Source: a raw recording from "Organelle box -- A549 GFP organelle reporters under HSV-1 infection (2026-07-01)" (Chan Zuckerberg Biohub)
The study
Live A549 human lung adenocarcinoma cells, each well carrying one GFP-tagged organelle marker, are left uninfected or given mCherry-tagged herpes simplex virus 1 (HSV-1) at MOI 3 and imaged on a spinning-disk confocal.

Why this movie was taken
It is one of 16 infected fields with this marker; 9 uninfected fields (well A3) are the control. The collection records organelles with and without virus; nobody chose this field for what it shows. Top left: GFP-tagged SLC3A2, a plasma-membrane marker, as a maximum projection that may not span the cells' whole depth. Top right: label-free phase reconstructed from brightfield, one plane. Bottom left: the virus's mCherry, which fills infected cells, one plane. Bottom right: Hoechst (DNA), one plane. There are 7 frames, at 0, 3, 6, 9, 12, 15 and 18 h after virus was added; 0.351 µm per pixel. Cells can move, divide or detach unseen between frames. Contrast is fixed, with gamma 0.7, and the brightest parts can saturate. Bleaching, drift and focus are not corrected. Fields of one well may overlap and are not independent replicates.

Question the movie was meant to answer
What, if anything, happens to the plasma-membrane marker, cell shape, nuclei and viral mCherry signal over 18 h after virus is added?

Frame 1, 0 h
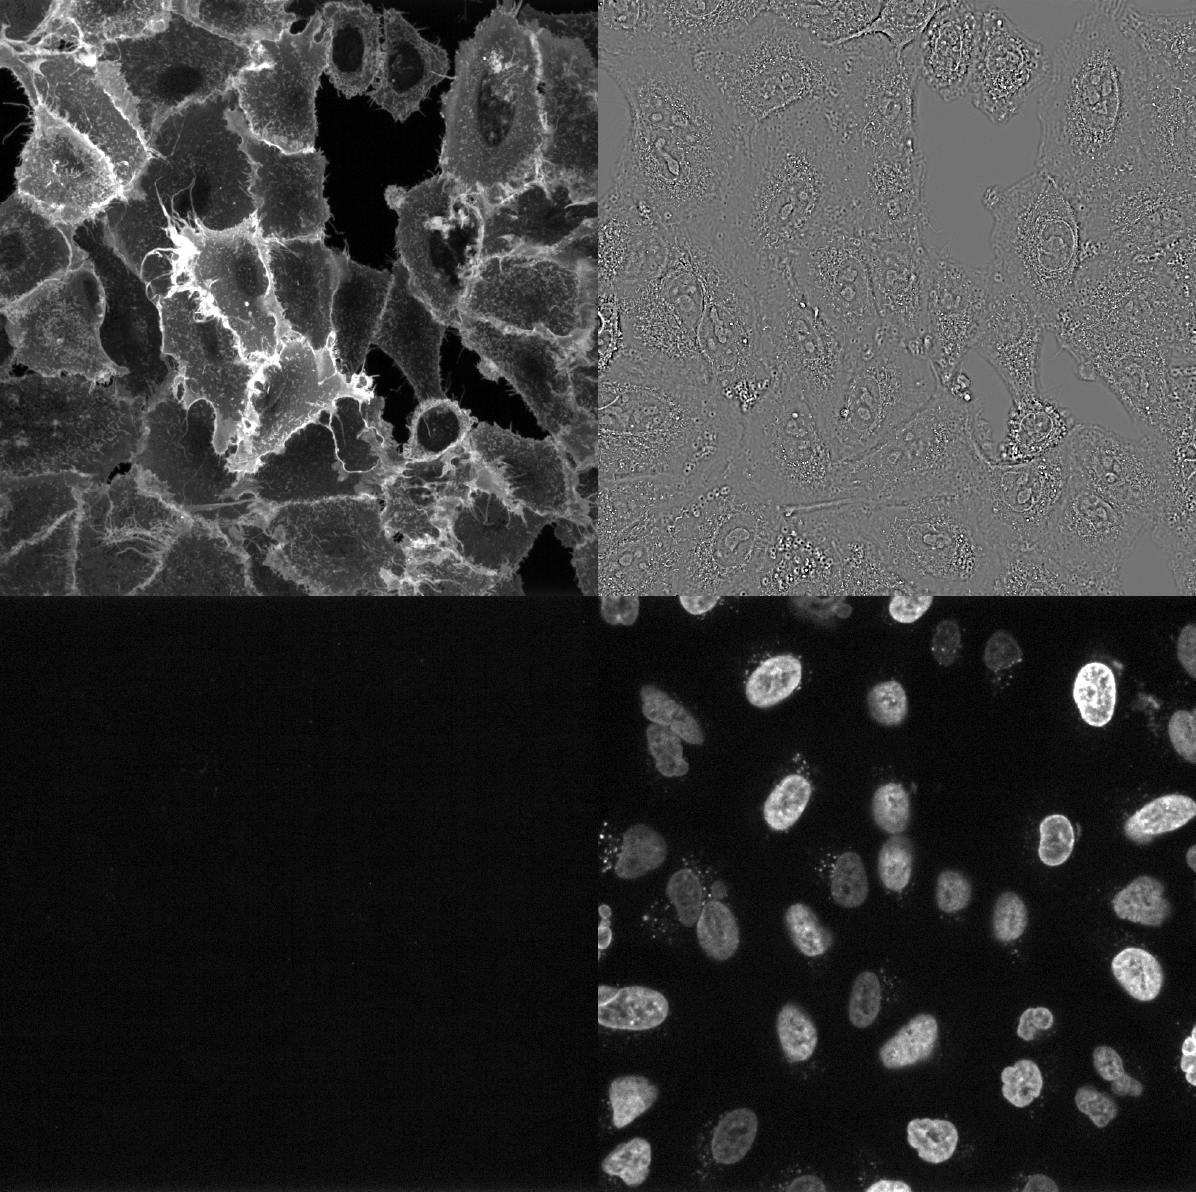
A near-confluent sheet of A549 lung carcinoma cells is at its starting point, with virus just added and no viral gene expression detectable yet. Tagged SLC3A2 (CD98 heavy chain) is a single-pass membrane glycoprotein known to carry amino-acid transporter light chains such as LAT1 to the surface and to bind β integrins, so it outlines each cell's plasma membrane. Here it marks flat, spread cells with short surface specks and ridges, probably microvilli, and fine filopodia or retraction fibres at free edges. It is strongest along contacts, where steep or overlapping membranes add up in the projection, and a central group has especially bright borders. Marker level differs widely between neighbours, so expression was uneven before infection.

Most nuclei are smooth ovals with textured chromatin, and phase shows nucleoli; a few nuclei are lobed, and one small cell near a gap is already rounded, so not every later rounded cell can be blamed on virus.

HSV-1 is known to fuse in, deliver its genome to the nucleus, and replicate there while remodelling chromatin, cytoskeleton and membranes. The mCherry channel is dark, as expected before the reporter is made. The experiment asks which cells switch it on, and whether surface, shape and nucleus change with it.

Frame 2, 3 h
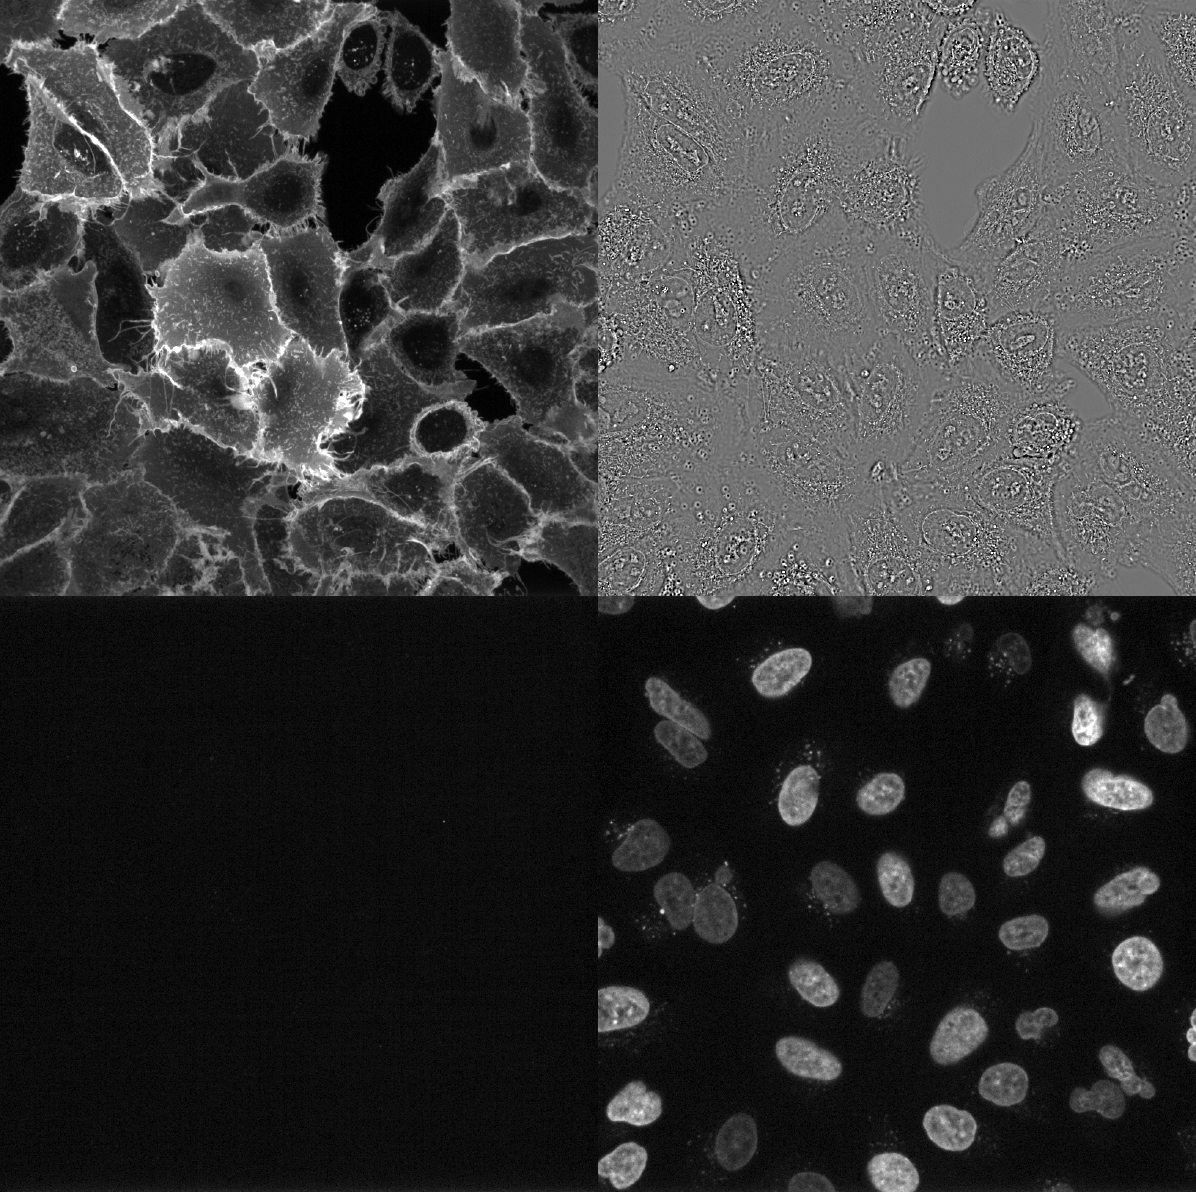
No cell has yet made detectable viral mCherry, so at 3 h the reporter cannot say which cells are infected. HSV-1 is known to start immediate-early transcription within hours of entry, so infection may be under way before enough fluorescent protein has been made and matured.

The sheet still behaves like growing, motile epithelium. Near the upper right, one large cell with a very bright nucleus has been replaced by two smaller cells whose nuclei are joined by a faint DNA strand. This is probably an unseen division that left a chromatin bridge, an error common in cancer cells. A neighbour bordering the gap may also have divided. The bright central cells have withdrawn their longest fibres and spread, while SLC3A2 still outlines their contacts.

Two cells at the top of the gap have contracted, with SLC3A2 puncta inside, probably endosomes or lysosomes. The small rounded cell has persisted. Without mCherry, neither can be blamed on virus.

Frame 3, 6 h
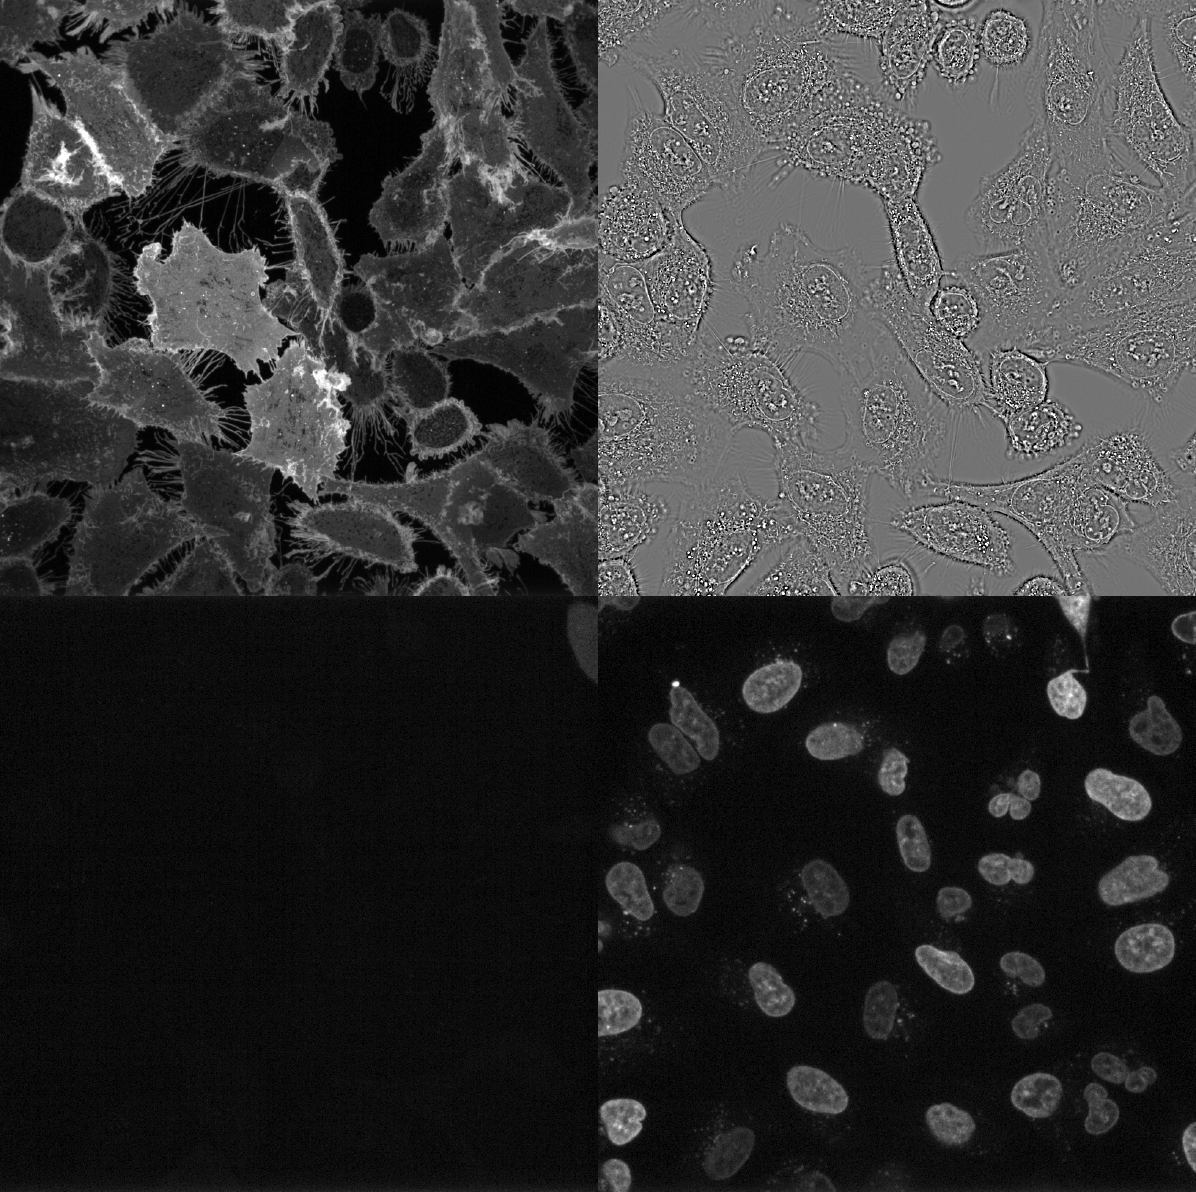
The sheet is starting to come apart: many cells have pulled in their margins and gaps now open where neighbours touched at 3 h, cutting the area the cells cover from about 96% to 88% of the field. Long, straight SLC3A2-positive fibres span these gaps, mostly retraction fibres left where adhesions held while the cell body withdrew. One bright central cell has probably narrowed into a spindle. The bright contact ridges have largely gone, probably because fewer membranes abut or overlap, while SLC3A2 still coats the cell surfaces.

The first clear viral mCherry appears in one cell at the upper right edge; a compact cell at the top is barely above background. The edge cell's nucleus has a Hoechst rim around a darker interior, though it is cut off by the field edge. Nuclei in a few reporter-dark cells, low on the right and at upper right, have also gained dark spots, so viral replication compartments may be forming before enough mCherry has built up. In Vero cells these compartments coalesce from about 4 h (PMC6832731). Other nuclei are smaller or more lobed, and the chromatin bridge persists.

Uninfected fields stay flat and joined and gain area over these hours, so imaging stress alone is an unlikely cause. Early infection, with HSV-1 weakening adhesion and reorganising actin, is the better guess, though no marker here reports it.

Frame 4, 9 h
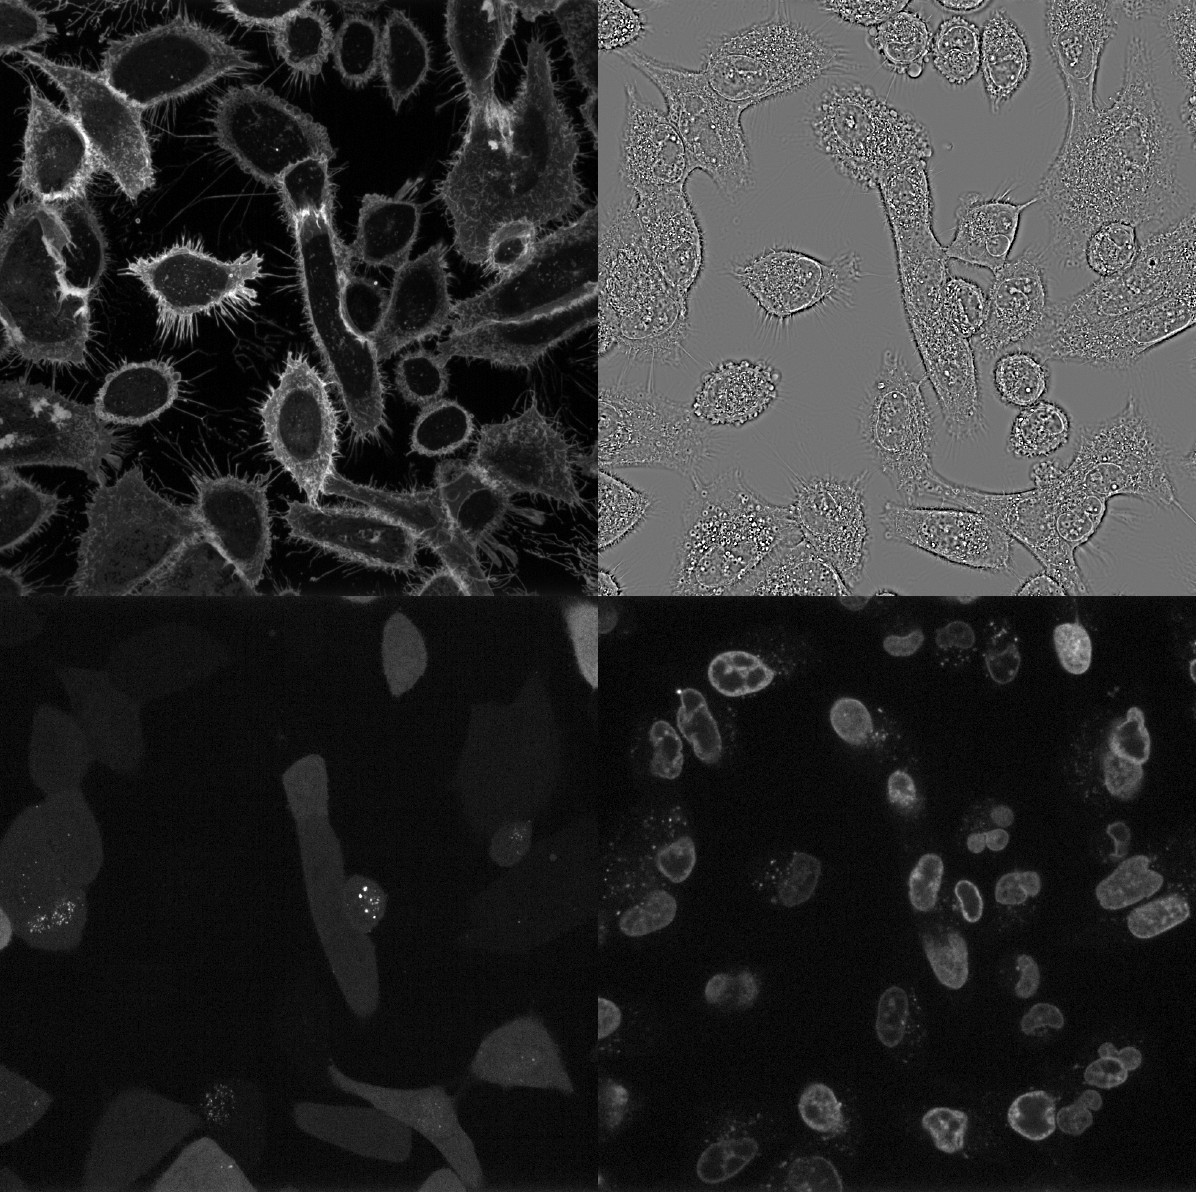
Viral gene expression now spreads across the sheet: mCherry fills many cells at very different levels, probably reflecting uneven genome dose and timing. Several nuclei have Hoechst-dark holes or a bright rim around a hollow interior, about a third of those that can be measured and almost none in uninfected fields. HSV-1 replication compartments are known to push chromatin outward this way (PMC6832731).

Cells contract and round further, and their cover drops from 88% to about 76% of the field, the largest loss in any interval so far. The bright star-shaped cell has shrunk to a small body with short spikes, leaving faint retraction fibres, yet it and a rounded neighbour lack clear mCherry, while some positive cells stay spread. Reporter and retraction are thus not tightly coupled. The SLC3A2-dark centres probably mean that thicker cells' upper membranes lie outside the projection, rather than marker loss.

Neighbours may be fusing. Two cells abutting end to end at 6 h now share one elongated SLC3A2 outline, two nuclei and even mCherry. At the upper right, two cells that were separate at 6 h, partly divided by a fibre-spanned slit, now form one outline with touching nuclei and even mCherry. Viral glycoproteins can cause this (PMC8472851), though overlap remains possible. A small cell, already round at 6 h, holds mCherry puncta, perhaps lysosomal or viral assemblies.

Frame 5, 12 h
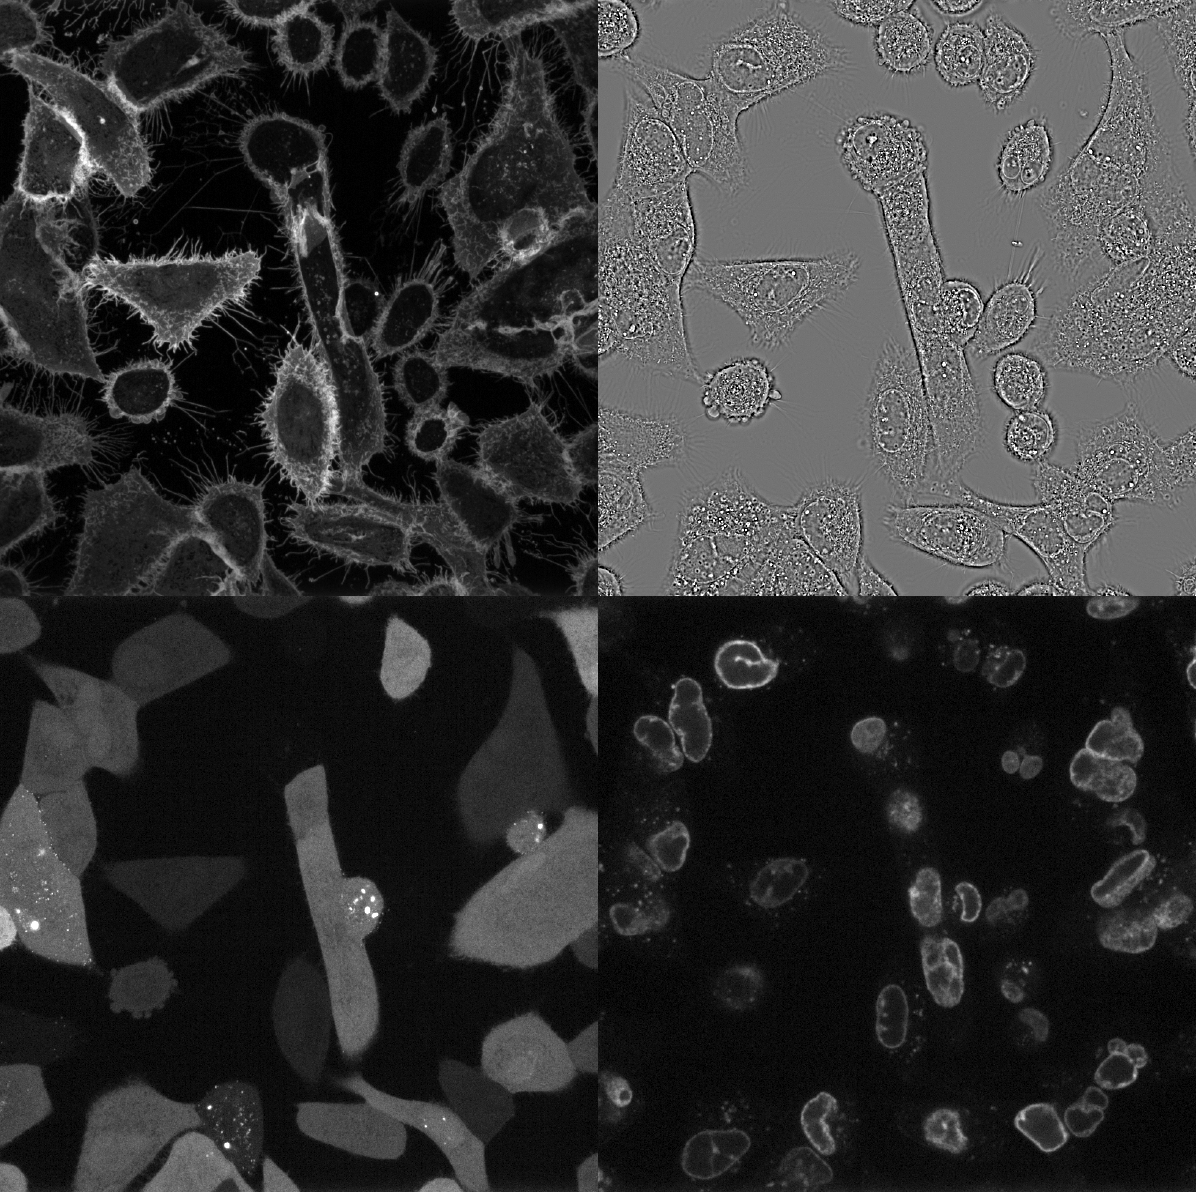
Viral gene expression rises across most of the sheet. mCherry brightens in nearly all positive cells and becomes clear in several that had little or none at 9 h: the star-shaped cell, its rounded, blebbing neighbour and the bright spindle beside the fused pair. Shape change had therefore preceded clear reporter in infected cells. It was also partly reversible, because the star-shaped cell has re-spread into a triangle, and the sheet as a whole has stopped losing area. Some rounded cells remain dark.

Replication compartments are probably enlarging and merging. In the upper left nucleus, several Hoechst-dark holes have become one hollow with a bright rim and an inward fold, and many other nuclei are now rim-like. Some of these nuclei also stand out slightly in mCherry, perhaps because soluble reporter enters them.

A further fusion is probably under way at the right, where the SLC3A2 border between two long cells has broken into segments while mCherry stays nearly even across it. Even mCherry alone is weak evidence: two cells at the left edge matched at 9 h but now differ. The elongated pair still matches, while the segment above it keeps a step in mCherry and an SLC3A2-bright boundary, so it is probably a separate cell. mCherry puncta have grown larger in some cells, perhaps aggregates or lysosomal accumulation. SLC3A2 still coats surfaces and fibres, with no clear loss over this interval, and a short bright streak has appeared in an upper left cell.

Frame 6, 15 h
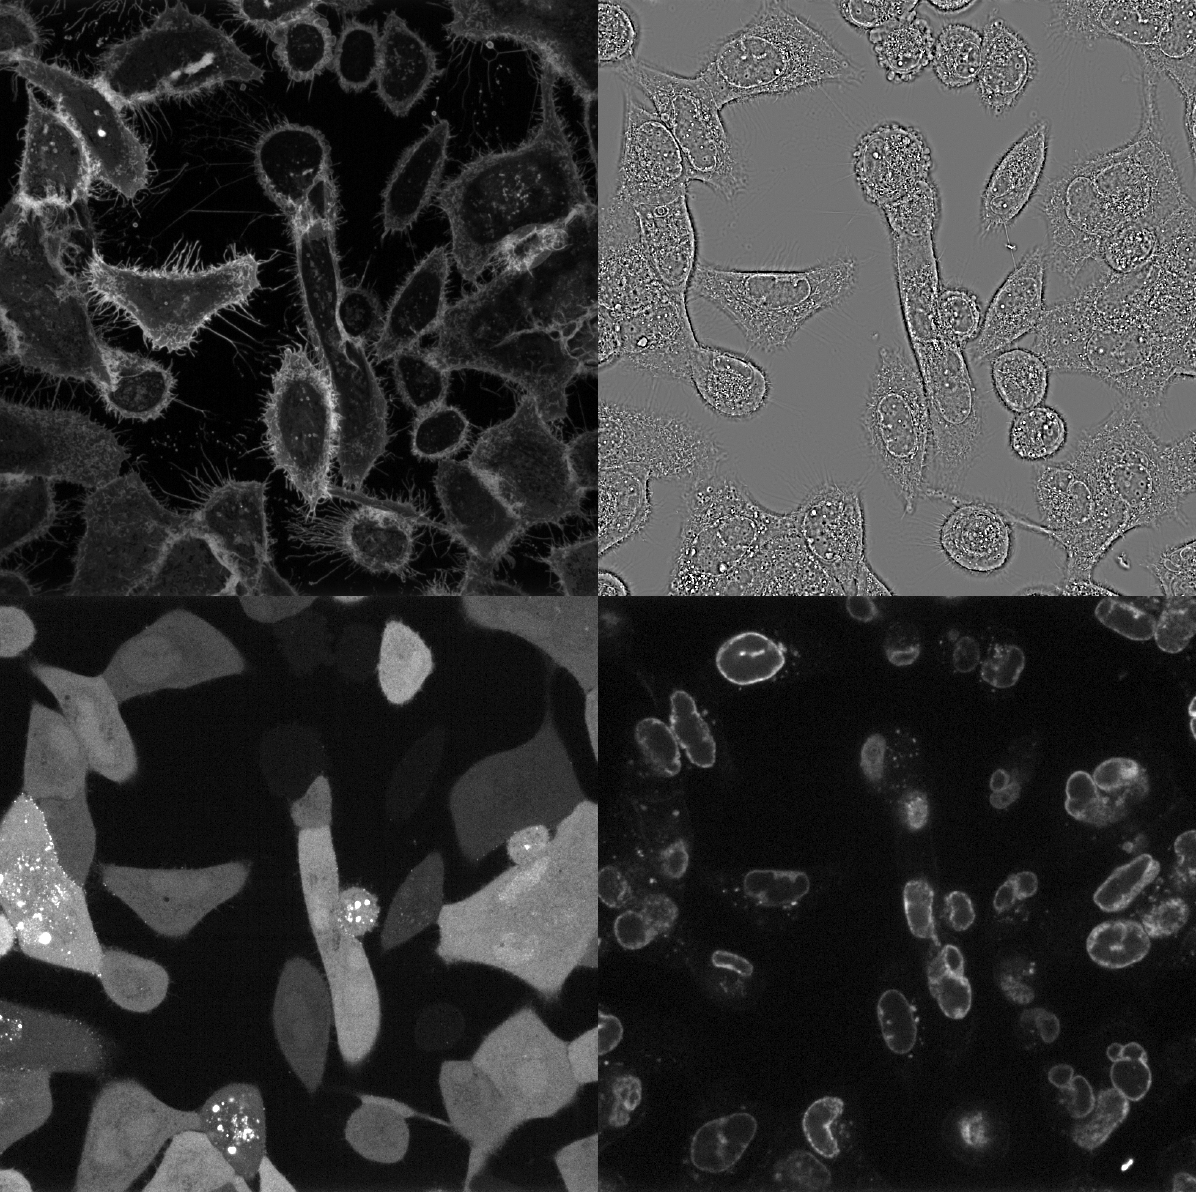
Viral expression is still building and reaching late starters: mCherry brightens in nearly all positive cells and appears in cells that were dark at 12 h, including a spindle right of the fused pair and, faintly, the large rounded cell above it. Several shrunken cells were therefore infected before their reporter was visible, or were infected later by spread from neighbours; the movie cannot separate these.

Rounding remains reversible. The blebbing cell has smoothed and now touches its puncta-rich neighbour, and two compact cells on the right have stretched into spindles, while an elongated cell near the bottom has rounded up. Beside it, a branched cell has lost its broad body and left a thin process; the dim cell next to it is suddenly almost as bright as the rest of its cluster, perhaps through fusion. In the large group at the right, the old SLC3A2 border has faded to a few fine folds and three or more nuclei lie in one evenly filled area, which strengthens the case for fusion. Actomyosin contraction and adhesion are probably still being remodelled, rather than cells simply dying.

More nuclei are Hoechst-hollow, including those of the triangular and formerly blebbing cells, as expected for growing replication compartments, and some still stand out in mCherry. SLC3A2 still coats the surface, and the bright streak in the upper left cell has lengthened near its nucleus, perhaps internalised or Golgi-held marker or a membrane fold.

